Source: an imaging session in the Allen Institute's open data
# A few degrees of gaze change which cells answer a picture

A neuron in the primary visual cortex of this mouse answered four flashes of a photograph in a row. Then the eye jumped by about four degrees, and the neuron fell almost silent, although the same photograph kept flashing. A second neuron, 200 µm away, took over. Seven seconds later the eye jumped back and the two swapped again.

That handover was the sharpest in this patch of cortex, but milder effects of gaze were common. Which picture a cell prefers is fairly stable. How strongly it answers on a given flash usually depends more on where the eye points than on running or pupil size. Eye position also explains part of why cells fluctuate together, and part of what happened when the mouse abandoned its task after 40 minutes. The recording also caught what appear to be dendrites of deeper neurons, producing rare, long calcium events.

## The circuit and the experiment

Excitatory neurons in layer 2/3 of primary visual cortex each analyse a small region of the retinal image, their receptive field. They combine input from layer 4 with input from their neighbours and from other areas, and they pass the result to higher visual areas. They are known to fire sparsely, and running is known to strengthen their visual responses.

One plane, 175 µm deep and about 400 µm across, was imaged 31 times a second in a four-month-old male mouse whose excitatory neurons made the calcium indicator GCaMP6f. After duplicates and one very noisy trace were set aside, the plane held 13 thin bright spots and 145 cells, some of the fainter of which may be pieces of dendrite. Response sizes are percentage rises in fluorescence, with the glow of the surrounding mesh of axons and dendrites, the neuropil, removed.

The mouse was head-fixed on a running disc. For an hour, one of eight photographs flashed for a quarter of a second every three quarters of a second, and licking when the picture changed earned water. A few flashes were omitted. Grey screen came before and after, and a short film closed the session. The mouse had learned the task with other pictures and had seen these in four earlier sessions, so they were no longer fresh.

For 40 minutes it ran at an average of 29 cm/s and caught 76% of 135 changes, while licking at 30% of 23 sham changes and often licking too early. Then, having drunk 0.74 ml, it quit. It mostly sat still and caught one of the remaining 108 changes. All measurements below come from this one session. Eye angles are estimated from video without calibration, and the true angles could be about twice as large.

## 1. A minority of cells carries the pictures

Only 41 of the 145 cells (28%) were clearly driven, meaning that they distinguished the pictures and averaged more than 3% for their best one, before or after the mouse quit. These cells were narrow in their tastes: the second-best picture typically drew a fifth of the best response. Together they identified the picture on 85% of held-out single flashes during work, where chance is 12.5%. Adding all the other cells raised this only to 87%, although their faint signals, perhaps partly leftover neuropil, reached about 60% on their own.

Each cell also had its own moment. Five reached half their peak within 50 to 70 ms of picture onset, and about two dozen did so between 125 and 255 ms. About ten did so at 280 to 425 ms, after the picture had gone, so roughly a quarter of the driven cells probably signal its disappearance. Two others were active mainly late in the grey gaps.

Many of the remaining cells were waiting for something else. Of those 104, 45 responded reliably to the film with peaks above 10%. One never rose above 18% during the whole hour of pictures, then rose by 150 to 490% at the same moment in all ten showings of the film. Such sparseness probably comes from a high firing threshold applied to specific input, so that eight photographs seldom contain what a given cell needs.

## 2. Small eye movements turn responses up and down

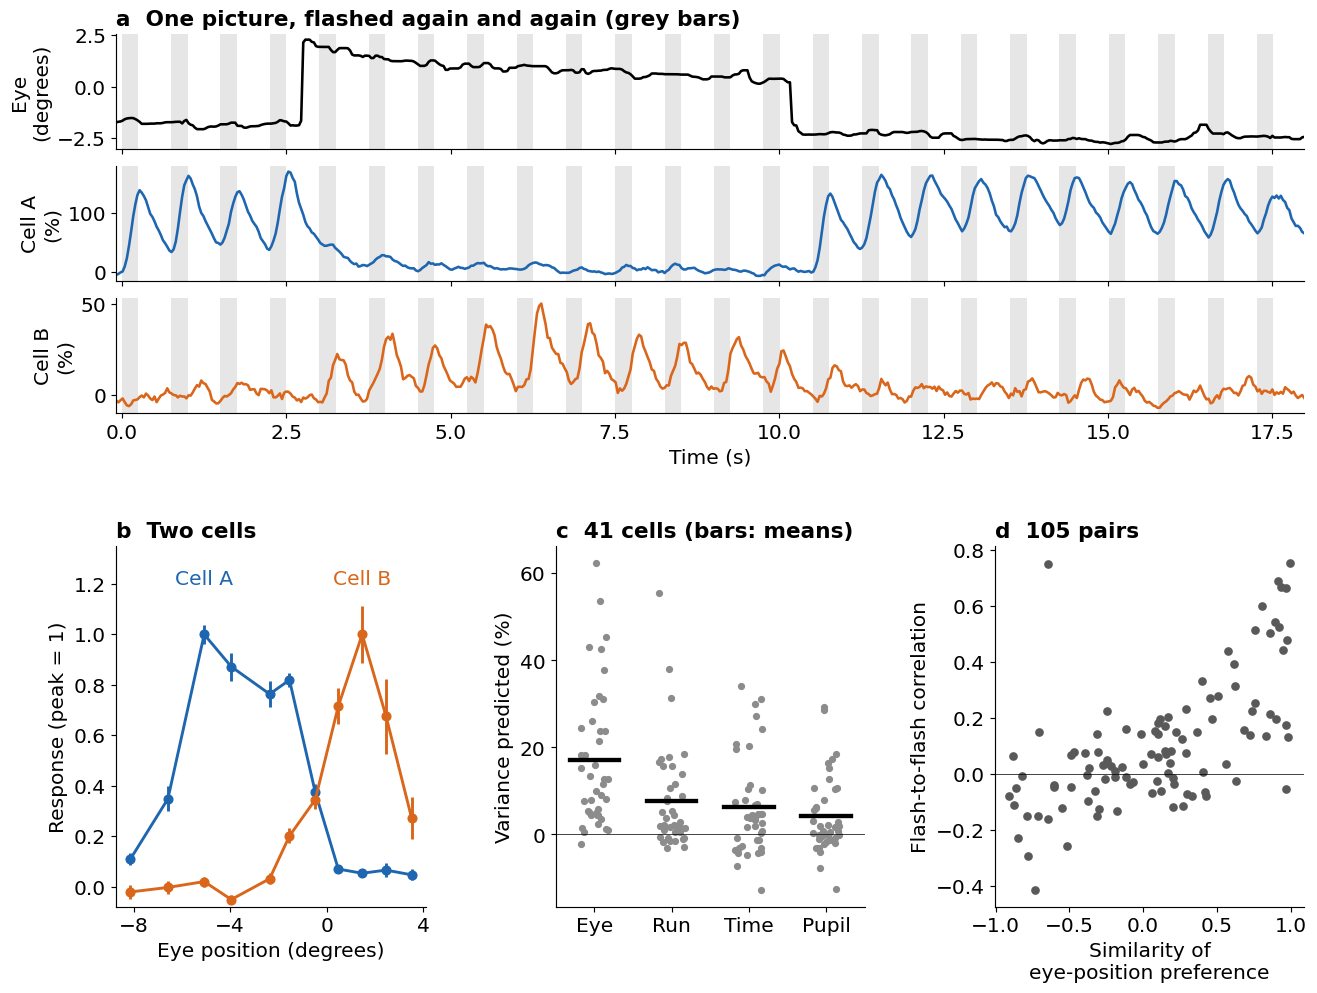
While it worked, the mouse made about ten quick eye movements a minute, typically of 3.5 degrees. Its eye stayed within a horizontal band about five degrees wide for 90% of the time. That small range was enough to change which cells responded (panel a).

Cell A is the clearest case. With the mouse running and the eye more than a degree to one side of its usual position, the cell answered 99% of 97 flashes of its picture. With the eye up to a degree to the other side, it answered 5% of 65. Its mean response fell from 101% to 9%. Over the whole hour it responded within a window of eye positions about six degrees wide. Cell B preferred the same picture but had a different window (panel b).

Most cells were less extreme, but 32 of the 41 depended on eye position even during sustained running, with speed, pupil size and time accounted for. Across the hour, horizontal eye position predicted on average 17% of the flash-to-flash variance in a cell's response to its best picture, tested on held-out flashes. It predicted about 12% in the typical cell, more than 25% in ten cells and 62% in cell A. On average, running predicted 8%, time in the session 6% and pupil size 4% (panel c). When the eye jumped between two successive flashes, responses tended to change in the expected direction in 36 of the 41 cells.

Movement of the brain in the imaging plane predicted 3% at most. Eye position also predicted nothing while an ineffective picture was showing, which argues against cells simply slipping in and out of focus. Some visual cortical neurons are known to respond to the eye movement itself (eNeuro, 2023, PMC10506534), but the effect here lasted as long as the eye stayed put, across many flashes.

The probable mechanism is optical. Turning the eye slides the photograph across the receptive field, bringing an edge into or out of register with the subregions that prefer light and dark. A firing threshold then sharpens a modest change of input into a switch, and the indicator probably exaggerates it further. An internal signal of eye position could also contribute, since the picture was never moved independently of the eye.

## 3. Cells that fluctuate together often share a view

The population as a whole shared little variability beyond that of the neuropil. With the average effect of each picture removed, the mean correlation between cells was 0.007, or 0.08 if most of the neuropil signal was left in. Cells that preferred the same picture were different. Among 105 such pairs, with the neuropil removed, correlations across flashes of that picture averaged 0.09 and ranged from −0.38 to +0.75. Pairs with different preferences averaged 0.01.

Eye position sorted these pairs into partners and opponents (panel d above). The more alike two cells' preferred eye positions were on one half of the trials, the more they fluctuated together on the other half (rank correlation 0.62). Cells A and B were the strongest opponents, and their correlation of −0.38 fell to zero once eye position was accounted for. What looks like mutual inhibition needs no connection between them at all.

The eye does not explain everything. The 15 most strongly coupled pairs averaged 0.52. Accounting for running and pupil size left 0.50, whereas accounting for eye position left 0.31. The strongest pair lay 265 µm apart, too far to share stray light, and kept a correlation of 0.48. The remainder could reflect common input, connections between similarly tuned cells, or eye movements too fine for the camera.

Cells with the same favourite picture also lay somewhat closer together than other pairs, 157 against 191 µm on average. That is expected if neighbours look at overlapping parts of the same photograph.

## 4. Quitting changes which cells respond, by two routes

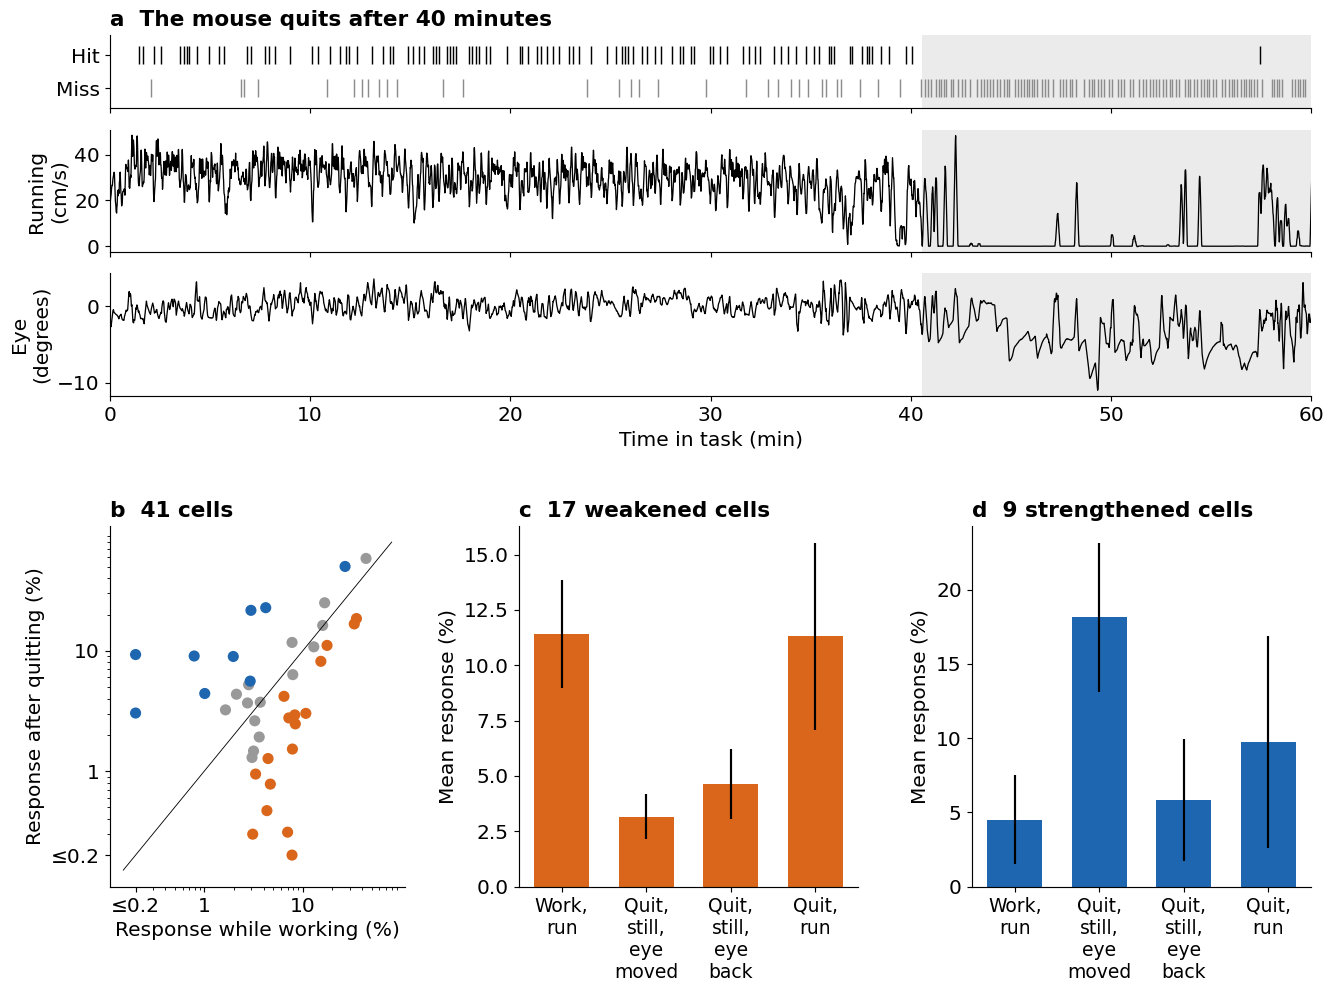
When the mouse gave up, several things changed together. Running fell from 90% of flashes to 13%. At rest the pupil was 12% narrower, and the eye settled about 4.5 degrees sideways and 2 degrees vertically from its working position (panel a).

The average response of the 41 cells hardly noticed: 8.7% before and 8.9% after. Yet 17 cells weakened significantly, typically to less than a third of their former response, and nine strengthened, typically more than fourfold (panel b). Preference was steadier than strength. Thirty-six cells kept their favourite picture between the two halves of the working period, and 31 kept it across quitting. Of the 24 that responded appreciably in both states, 20 kept it.

The two groups seem to have changed for different reasons. These can be partly separated because the resting mouse sometimes undid the sideways shift of its eye, though little of the vertical one, and sometimes ran briefly.

The weakened cells partly followed running, or the arousal that comes with it (panel c). They averaged 11.4% during working runs and 3.2% at rest with the eye displaced. Returning the eye restored little, to 4.6%. Late bouts of running raised the response in 14 of the 17 cells, although the mouse was still largely ignoring the task. The mean returned to 11.3%, but only because three strong cells overshot, and the typical cell regained about two-thirds of its working response. Stops during work also halved the responses of this group. This matches the known boost from locomotion, which involves local inhibitory neurons in ways that remain debated (Pakan and colleagues, eLife, 2016).

The strengthened cells mostly followed the eye (panel d). They rose from 4.5% to 18.1% at rest with the eye displaced. When the equally still mouse held its eye in the working range, all nine fell back, to a mean of 5.8%. They could easily be mistaken for neurons that favour rest, but most probably just had a better view.

The balanced average also hides a loss. Pictures could be identified from 71% of flashes after quitting, against 83% for an equal stretch of work. Slow drift plays a part too, as the tissue crept about 10 µm sideways and may have moved in depth. A few cells faded long before the mouse quit, and cells whose resting brightness rose most tended to gain response (rank correlation 0.45). Drift cannot readily explain the reversals with running and eye position, but the counts of 17 and nine probably include some of it.

## 5. Responses halve when the mouse stops for its reward

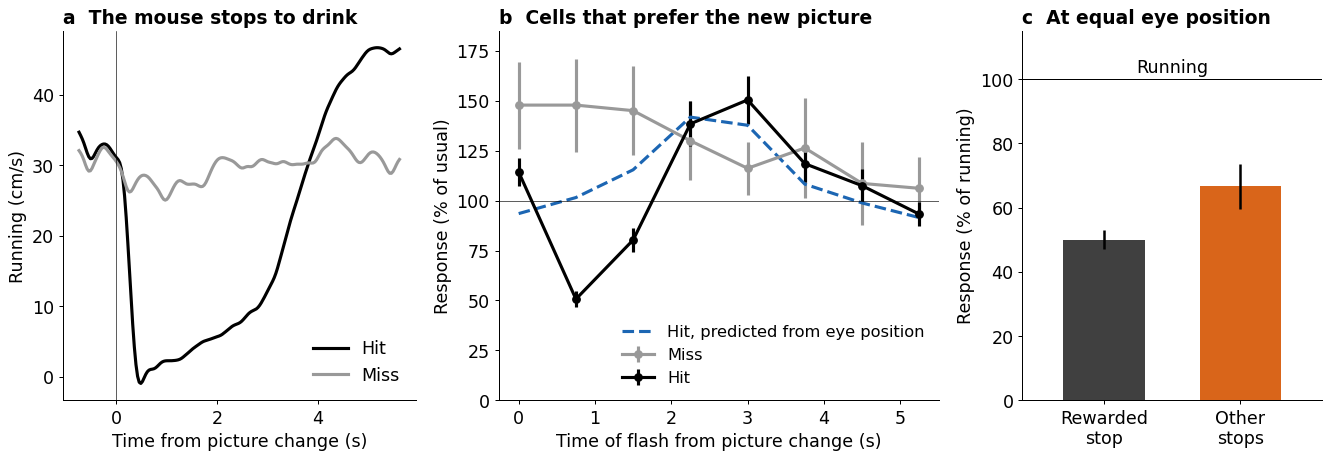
A change of picture evoked more activity than a repeat, as is usual in this task. The neuropil response was about twice as large, both during work and after quitting, so the enhancement needs no interest in reward. It probably reflects inputs that have not yet adapted to the new picture. The 41 driven cells showed it only weakly for their favourite pictures. During work their mean response rose by about 35% in the first quarter second and 20% overall, and just 23 cells rose at all.

What followed a successful detection affected them more. The mouse began braking within 0.2 s of the change, well before its first lick at 0.51 s, and slowed from 33 to about 1 cm/s (panel a). On the next flash, cells that preferred the new picture gave only 51% of their usual response, and 38 of the 41 were reduced (panel b). After missed changes, when the mouse ran on, the same flash gave about 150%, although this rests on only 19 flashes. After quitting, it gave an ordinary resting response. Repetition alone therefore does not cause the dip.

Nor does eye position, which predicted a normal response at that moment. Stopping can account for most of it. Compared with running at the same eye position, rewarded stops left 50% of the response, and other stops, mostly late in the working period, left 67% (panel c). The dip is probably in large part the loss of the boost from locomotion, with licking or reward perhaps adding the rest. The brain also shifted by about a micrometre during braking. It shifted as much when the mouse slowed briefly for an unrewarded lick, and responses then stayed near normal, although movement in depth was not measured.

Three seconds after the change, the mean response overshot to 150%. By then the eye had drifted nearly two degrees, and this drift alone predicted 138%. The overshoot came mostly from a few cells that favoured that eye position, while the typical cell gave 109%. A sequence that resembles adaptation followed by rebound thus largely tracks what the animal does after a reward.

## 6. Probable dendrites produce rare, long calcium events

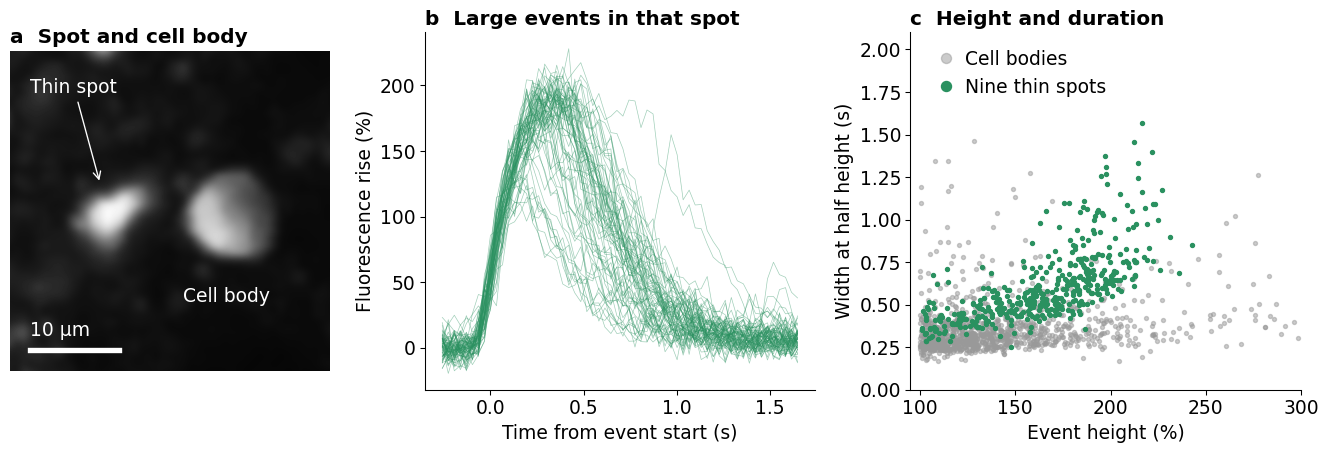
Nine of the thin spots each produced at least 20 events that more than doubled their fluorescence. They measured 4 to 6 µm across, roughly half the width of a cell body, and showed no nucleus. Their appearance suggests apical dendrites cut in cross-section on their way up from deeper neurons, possibly in layer 5. The parent cells were not seen.

Their 442 large events had a distinctive shape. Height approached a ceiling near 200%, beyond which events grew longer instead, up to 1.6 s. Among the taller events, those in the spots lasted 0.64 s at half height and comparable ones in cell bodies 0.35 s. They came with no extra brain movement.

The spots averaged only about 0.7 such events a minute each during the task, at much the same overall rate before and after quitting. Most of the nine favoured particular pictures. The events were tied to the flashes but started late, a median of 0.39 s after picture onset. Almost none began in the first tenth of a second, and 82% began when the screen was grey again, against 67% expected by chance.

Two spots were especially sensitive to change. They produced an event on 9 and 11 of the 31 changes to their favourite picture, against 4% and 5% of its repeats, and did so on both detected and missed changes. Changes to other pictures seldom set off any spot, so this is no general alarm signal.

In slices of mouse visual cortex, layer 5 neurons generate dendritic calcium spikes when they fire bursts faster than about 90 Hz (PLoS Computational Biology, 2015, PMC4358988). In awake mice, calcium events in their apical dendrites are tightly coupled to activity in the cell body (eLife, 2019, PMC6974354). A reasonable guess is that these events mark bursts with regenerative calcium entry. Their ceiling, and some of their length, may simply reflect saturation of the indicator.

## 7. These excitatory cells say little about expectation or choice

Omitted flashes left the population quiet. Only one cell convincingly became more active, and it seems to prefer blank screens in general. It produced 10 to 11 calcium events a minute during the long grey periods, 2.5 during the task and 0.2 during the film. Release from visual suppression could explain this without any prediction of the missing picture. Electrical recordings in the same task led to a similar conclusion, with firing in visual cortex ramping straight through omissions (Science Advances, 2025, PMC12094227).

The cells showed no sign of having failed to see the changes that the mouse missed, although it missed only 33 while working. During work, the population identified the new picture on 89% of detected changes and 88% of missed ones. For the same picture, its summed response in the first quarter second did not differ reliably between the two.

One coincidence is tempting. The only picture that none of the 41 cells preferred was the one the mouse detected worst, on 4 of 15 changes. But another picture with few cells, and the weakest neuropil response during work, was detected on all 18. Across the eight pictures, local response strength did not reliably predict success. This patch views only a small part of the screen, and the decision presumably draws on many others.

What these cells supply is a sparse description of what currently falls on their piece of retina, scaled by what the animal is doing. A shift of a few degrees hands part of that description to different neurons. A readout of the driven cells fitted at one eye position identified 91% of flashes there and 73% with the eye four degrees away. Recognising that the picture has stayed the same probably falls to circuits that pool across many such cells.

